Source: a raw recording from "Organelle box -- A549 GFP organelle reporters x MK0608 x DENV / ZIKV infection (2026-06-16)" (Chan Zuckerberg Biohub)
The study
Live A549 human lung adenocarcinoma cells carry one GFP organelle marker and one mCherry virus reporter. Wells are uninfected or infected with the virus matching the reporter (dengue or Zika), with the replication inhibitor MK-0608 or its solvent DMSO.

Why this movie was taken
It is one of 16 fields of the Zika-infected, DMSO (vehicle) well; the other wells with this marker are uninfected with DMSO, uninfected with MK-0608, and Zika with MK-0608 (30 uM). Nobody chose it for what it shows. Top left: GFP-G3BP1, a stress granule marker (maximum projection, perhaps not the cells' full depth). Top right: label-free phase, one plane. Bottom left: mCherry pAL17, a Zika translocation sensor; from general knowledge, such sensors are anchored in the endoplasmic reticulum and move into the nucleus once cut by the viral protease. Bottom right: merge, GFP green, mCherry magenta. Spinning-disk confocal, 0.353 µm per pixel, gamma 0.7, fixed contrast; the brightest parts can saturate. Four frames, at 0, 6, 12 and 18 h after the first; filming began a few hours after virus was added (exact delay and dose not given). Cells can move, divide or detach unseen between frames; bleaching, drift and focus are uncorrected.

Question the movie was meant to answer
Do the distributions of G3BP1 and of the sensor change over 18 h in Zika-exposed cells without the antiviral, and if so, when and in which cells?

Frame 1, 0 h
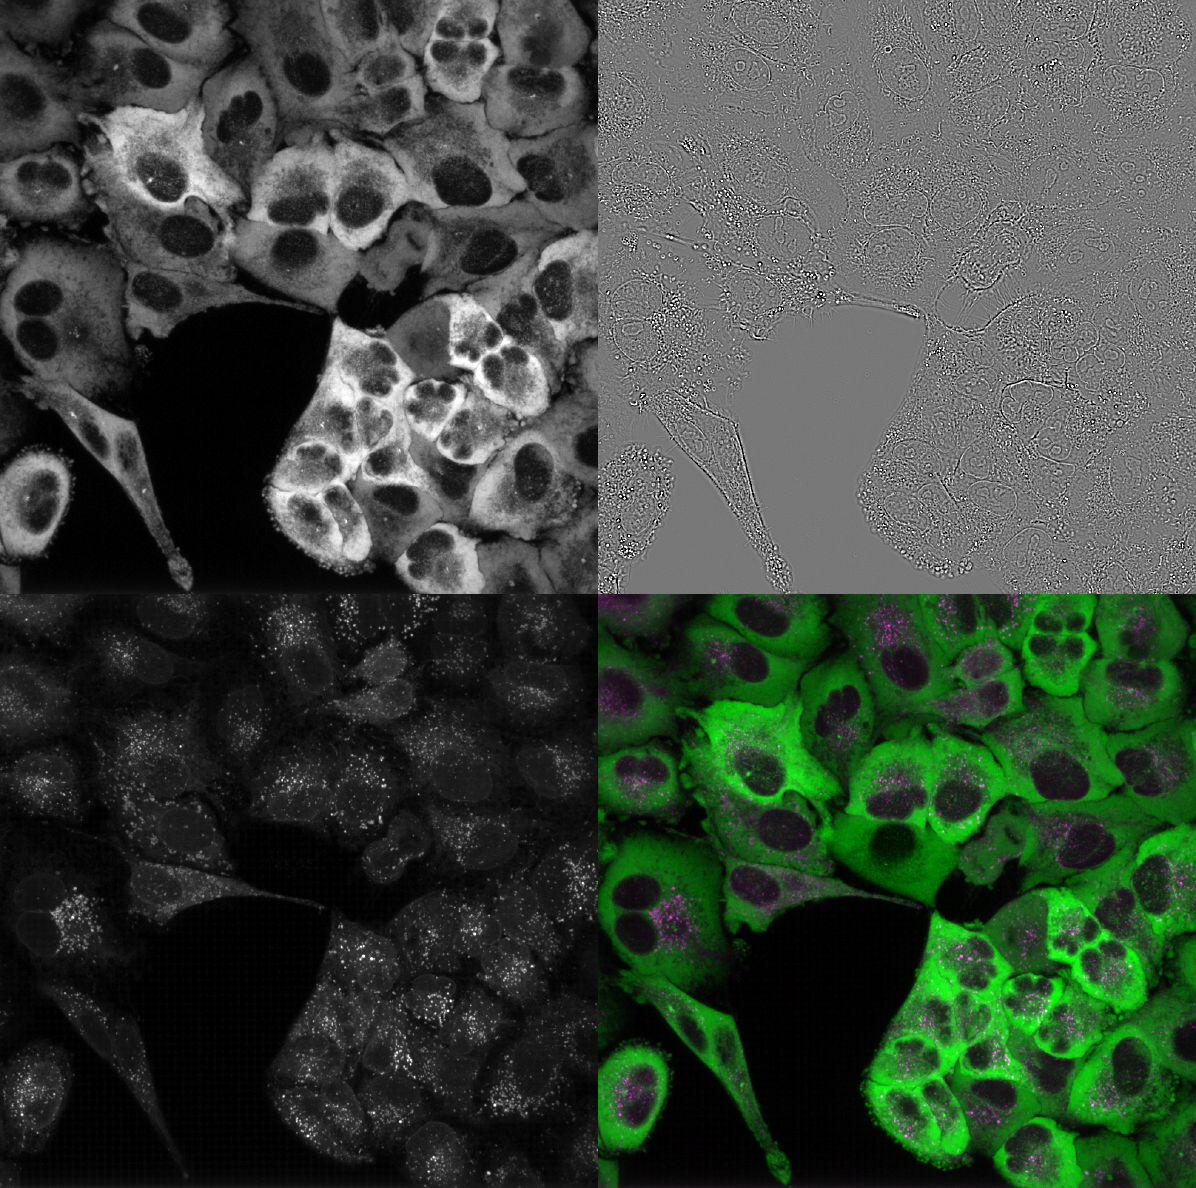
These A549 lung epithelial cells report on two sides of a Zika infection. G3BP1 is a cytosolic RNA-binding protein that condenses with stalled mRNAs into stress granules when translation initiation is blocked, for example after PKR senses double-stranded viral RNA; in other work, Zika often suppresses this response. The pAL17 sensor should stay tethered to the ER until the viral NS2B-NS3 protease, made once the incoming genome is translated, cuts it and frees mCherry to enter the nucleus. With only vehicle present, replication can proceed in any cell the virus has entered.

For now, neither reporter signals a response. G3BP1 is spread through the cytoplasm and largely excluded from nuclei; the rare small specks do not amount to a stress-granule field. Its level varies between neighbours, probably from unequal expression and cell thickness. The sensor forms a faint cytoplasmic haze with juxtanuclear puncta, perhaps lysosomes holding acid-resistant mCherry, and no nucleus has clearly filled; the cell below the bright central pair has almost no sensor, so it could not report cleavage. Infection may simply be too early to detect. Most cells are spread and attached around a cell-free gap, and the lobed or multiple nuclei in the bright cluster beside it, already present, cannot be assigned to virus.

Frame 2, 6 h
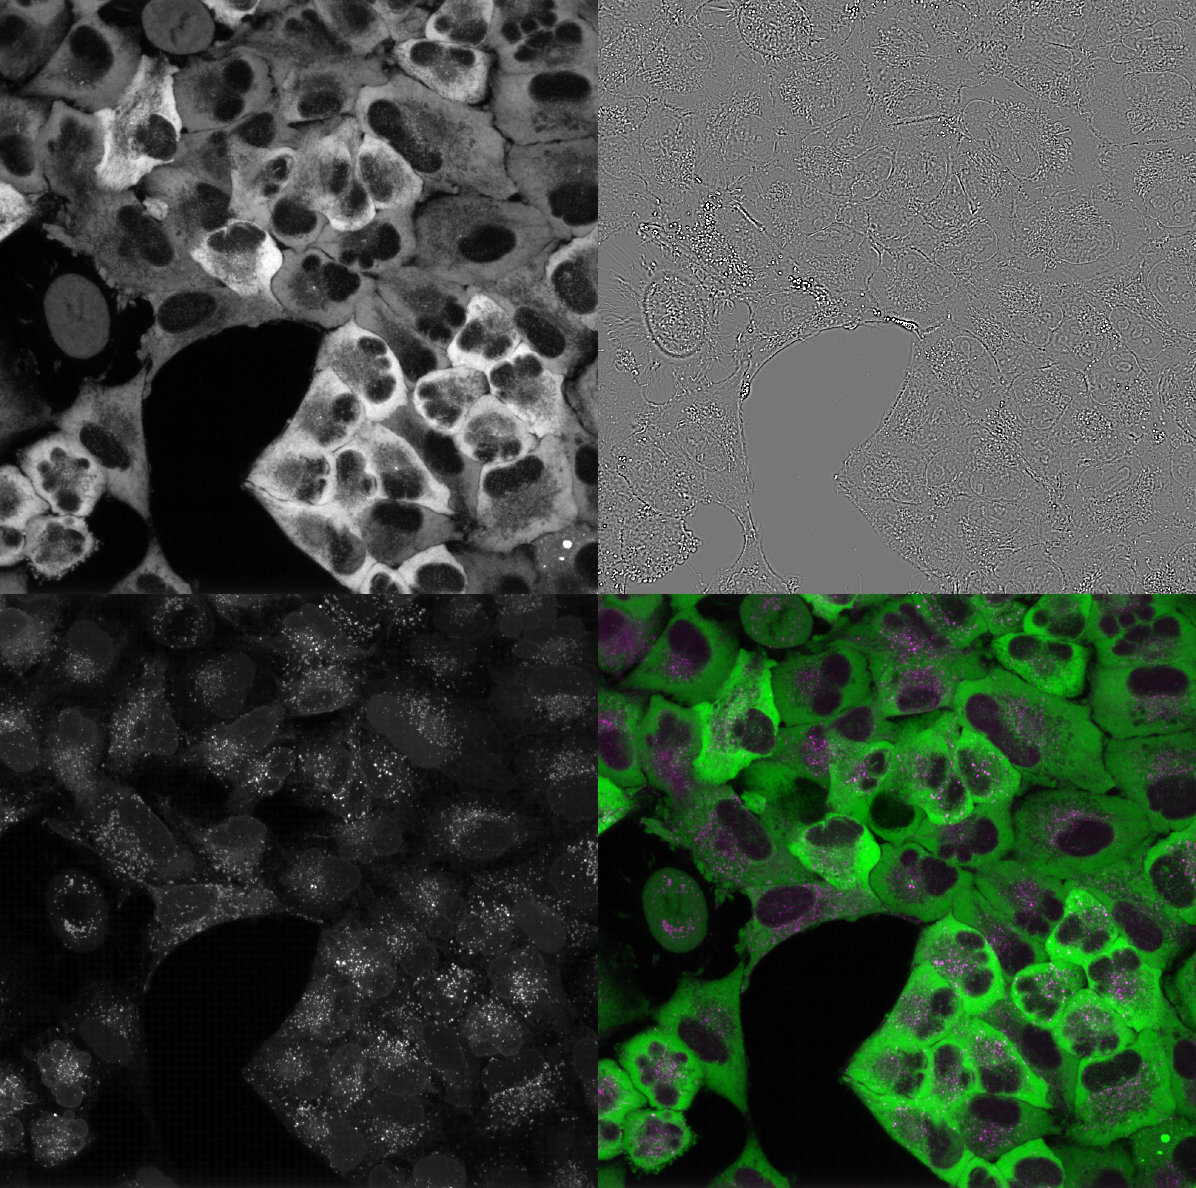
The cells keep moving and dividing, but the population as a whole shows no clear response to Zika yet. G3BP1 remains diffuse in nearly all cytoplasm, so there is no widespread stress-granule assembly. One exception is a spread cell at the field edge: a body about 3 µm across, a smaller one and several finer puncta lie in its cytoplasm, so they are probably G3BP1 condensates. Its sensor is too faint to say whether protease is present. Elsewhere the sensor still sits mainly in haze and juxtanuclear puncta. A few nuclei are smooth discs, and one elongated nucleus above the bright cells is about three times as bright as its cytoplasm, perhaps the first release. Such discs are not clearly commoner than in uninfected wells, so cleavage is not established across the field. This fits either few infected cells or too little protease so far.

Two cells have rounded up in mitosis. G3BP1 fills their centres around dark chromosome plates, because the open nuclear envelope lets it mix in without viral action. The one left of the gap, where a large binucleate cell lay, has withdrawn from its surroundings. Lobed nuclei are present both beside and above the gap, as some were at 0 h; uninfected cells in this experiment have them too, so they are not evidence of infection.

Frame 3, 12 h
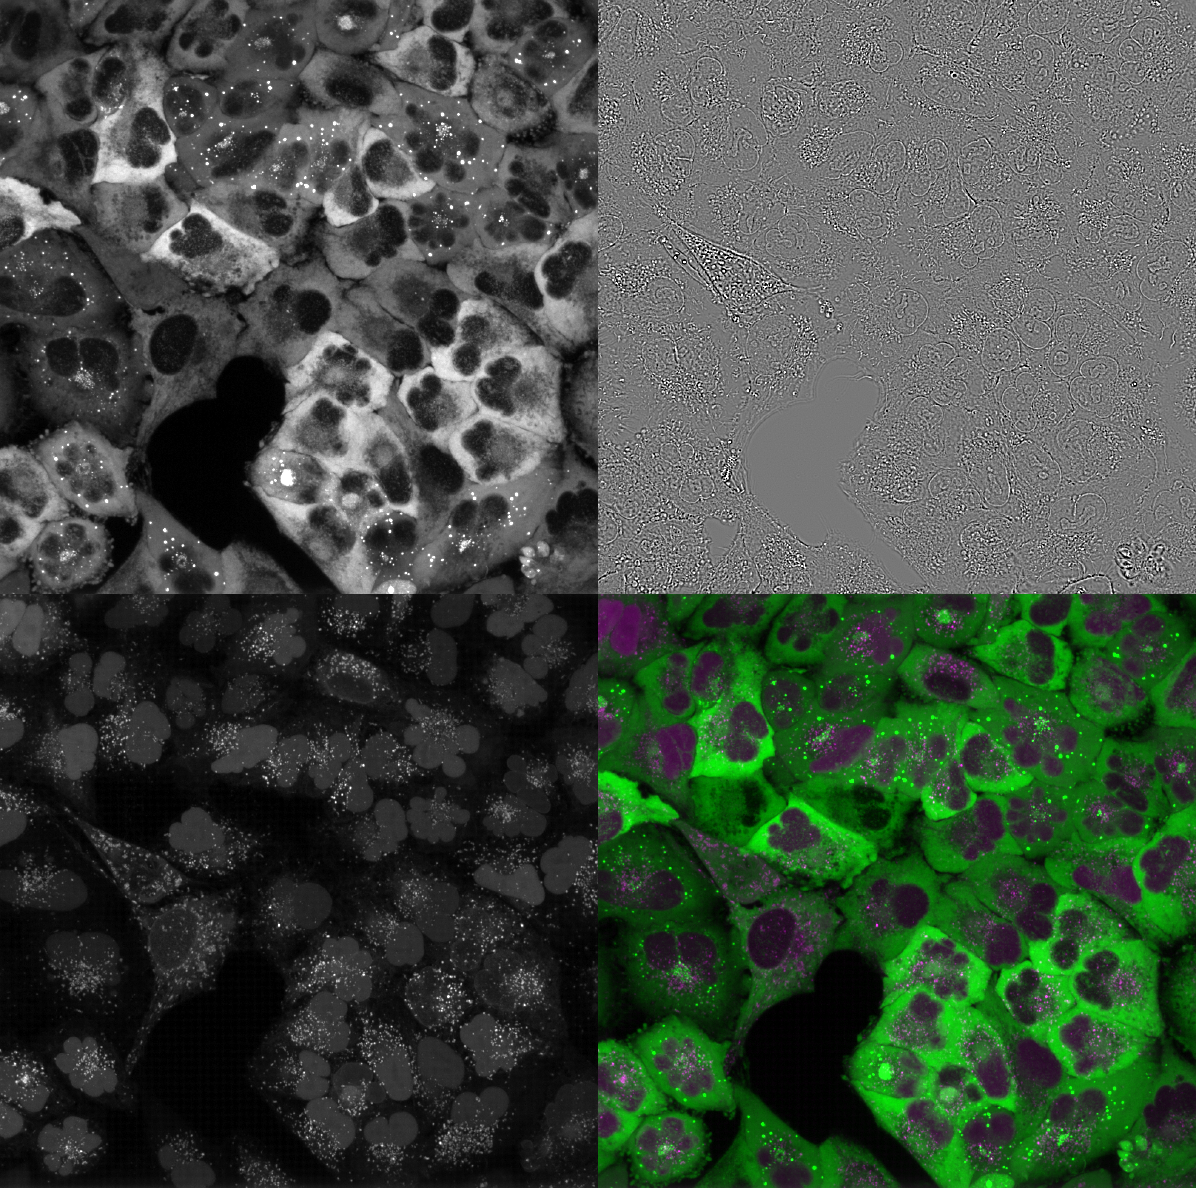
Zika protease is now probably active in most of these cells. The sensor fills many nuclei as a smooth signal, including in the lobed cluster beside the gap, while the cytoplasmic haze falls, as expected once NS2B-NS3 frees mCherry from the ER. Uninfected wells show neither change, and the earlier "few infected cells" reading is now unlikely. A cell above the gap is a useful contrast: its sensor remains cytoplasmic, its nucleus is oval and its G3BP1 is diffuse.

G3BP1 has condensed in only some cells with nuclear sensor, as bright peripheral granules plus finer puncta beside or between nuclear lobes. The granules are probably stress granules, perhaps triggered by PKR sensing viral RNA; in other work on Zika-infected A549 cells, eIF2α phosphorylation needs PKR and appears after 12 h of infection (PMC10653888). The finer puncta may mark G3BP1 near replication membranes. Most strongly expressing neighbours remain diffuse despite filled nuclei, so cleavage does not guarantee granules; viral suppression or timing could explain this.

Many nuclei are indented around a central cytoplasmic zone. Virus-driven ER remodelling could add to this, but uninfected cells also have lobed nuclei, so shape alone does not show it. Spread cells now occupy the rounded cell's place, consistent with completed mitosis. A cluster of swollen blebs at the field edge suggests a cell breaking up, from an unknown cause.

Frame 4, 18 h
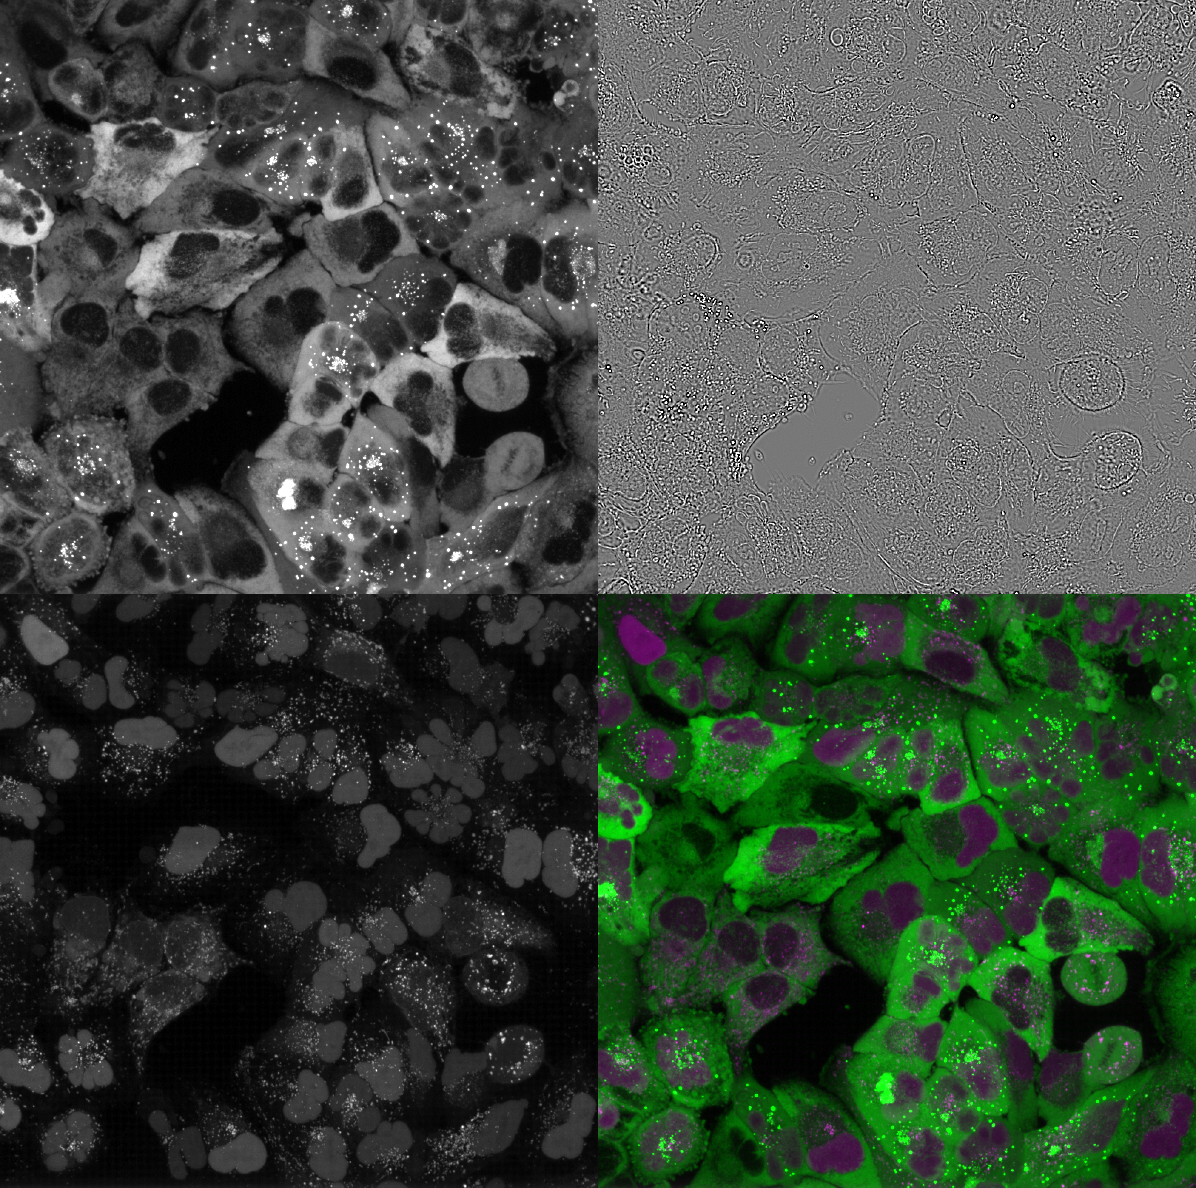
The infection programme has advanced: stress-granule-like condensation now follows protease activity into more cells. Sensor mCherry fills many nuclei more strongly and the cytoplasmic haze has fallen to about half its 6 h level, as expected if NS2B-NS3 keeps releasing it. In the bright cluster beside the gap, several cells that had diffuse G3BP1 at 12 h now hold coarse granules, so for them the earlier mismatch was probably delay rather than lasting viral suppression. Others with filled nuclei remain diffuse. The central puncta are more numerous and have brightened, and are at least as bright as the peripheral granules. They are therefore strong condensates, but brightness cannot tell whether they lie at replication membranes, which in other cells gather beside the nucleus around the centrosome (PMC13517270). One large condensate has roughly doubled in area, from about 19 to 40 µm², and become lobed.

Cells with mostly cytoplasmic sensor, including the oval-nucleus group left of the gap, still lack granules. That group covers the place of a granule-bearing cell as well as that of a cytoplasmic-sensor cell seen at 12 h, so it probably spread or divided from such cells; the granule-bearing cell moved or detached unseen, and its death is not shown.

Two cells have rounded up around chromosome plates that exclude G3BP1, so mitosis continues. With their envelopes open, the sensor cannot show whether they are infected.

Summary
Zika's NS2B-NS3 protease, made from the incoming genome, should cut the ER-anchored sensor and send mCherry into nuclei. Viral RNA can also activate PKR, stall translation and condense G3BP1 into stress granules, a response Zika often dampens: in Huh7 cells 1 to 25% of infected cells had granules, depending on the marker (PMC6613768). At 0 and 6 h the sensor was mainly cytoplasmic haze and puncta, and G3BP1 was diffuse in nearly every cell; at 6 h one cell already held condensates and a few nuclei hinted at release. By 12 h most nuclei had filled with sensor, probably because protease had accumulated, and G3BP1 granules had appeared in a subset. By 18 h many nuclei were brighter and granules had spread into the bright cluster beside the gap, where sensor release was visible at 12 h before most granules formed. Some cells with filled nuclei stayed diffuse, so individual cells differ in the onset or strength of the response. A minority kept the sensor cytoplasmic and lacked granules. Cells rounded up around chromosome plates at 6 and 18 h, so division continued in some.

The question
Largely answered. Both distributions changed: 0 and 6 h are near baseline, 12 h is the first clear change and 18 h its extension. Sensor entered most nuclei between 6 and 12 h. Bright G3BP1 spots went from 77 and 54 at 0 and 6 h to 347 and 542 at 12 and 18 h, mainly in cells with nuclear sensor. Cells with clearly cytoplasmic sensor generally lacked granules. A second field of this well behaved the same way. Fields from two uninfected wells, with DMSO or MK-0608, showed neither change over 18 h. In two fields of the Zika well with MK-0608, sensor release became clear only by 18 h, in a minority of nuclei, and only a few cells had granules. Both changes therefore appear to need infection and to depend on replication, though each condition is one well and MK-0608 delayed release rather than abolishing it. Six-hour gaps hide the order in the earliest responders and make many identities uncertain; sensor-poor and mitotic cells cannot report cleavage.

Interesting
Lobed nuclei preceded visible sensor release, being present at 0 h, and they occur in uninfected wells at every time. They are therefore a feature of these cells, perhaps from aberrant division, and not a mark of infection. By a crude outline measure, indented nuclei were somewhat commoner at 18 h in the two Zika fields (about 60%) than in the two uninfected fields (about 40%), so viral ER remodelling may add to it. Low confidence. Stain for NS3, dsRNA and lamin.

At 12 h granules were about half as dense in the most strongly expressing cells as in the rest, and by 18 h only the very brightest cells lagged. Abundant G3BP1 would be expected to favour condensation, so unequal infection timing or PKR signalling may matter more; condensation itself also lowers the diffuse signal. Moderate confidence. Track cells every 15 minutes and stain for phospho-eIF2α and dsRNA.

One compact body in a bright cell at 12 h had apparently become a larger, lobed aggregate by 18 h, about twice the area. It may be fused granules, a hardened condensate or a G3BP1 overexpression artefact. Low confidence. Test it with photobleaching recovery, poly(A) RNA and eIF3 staining, and cycloheximide, which should dissolve true stress granules.

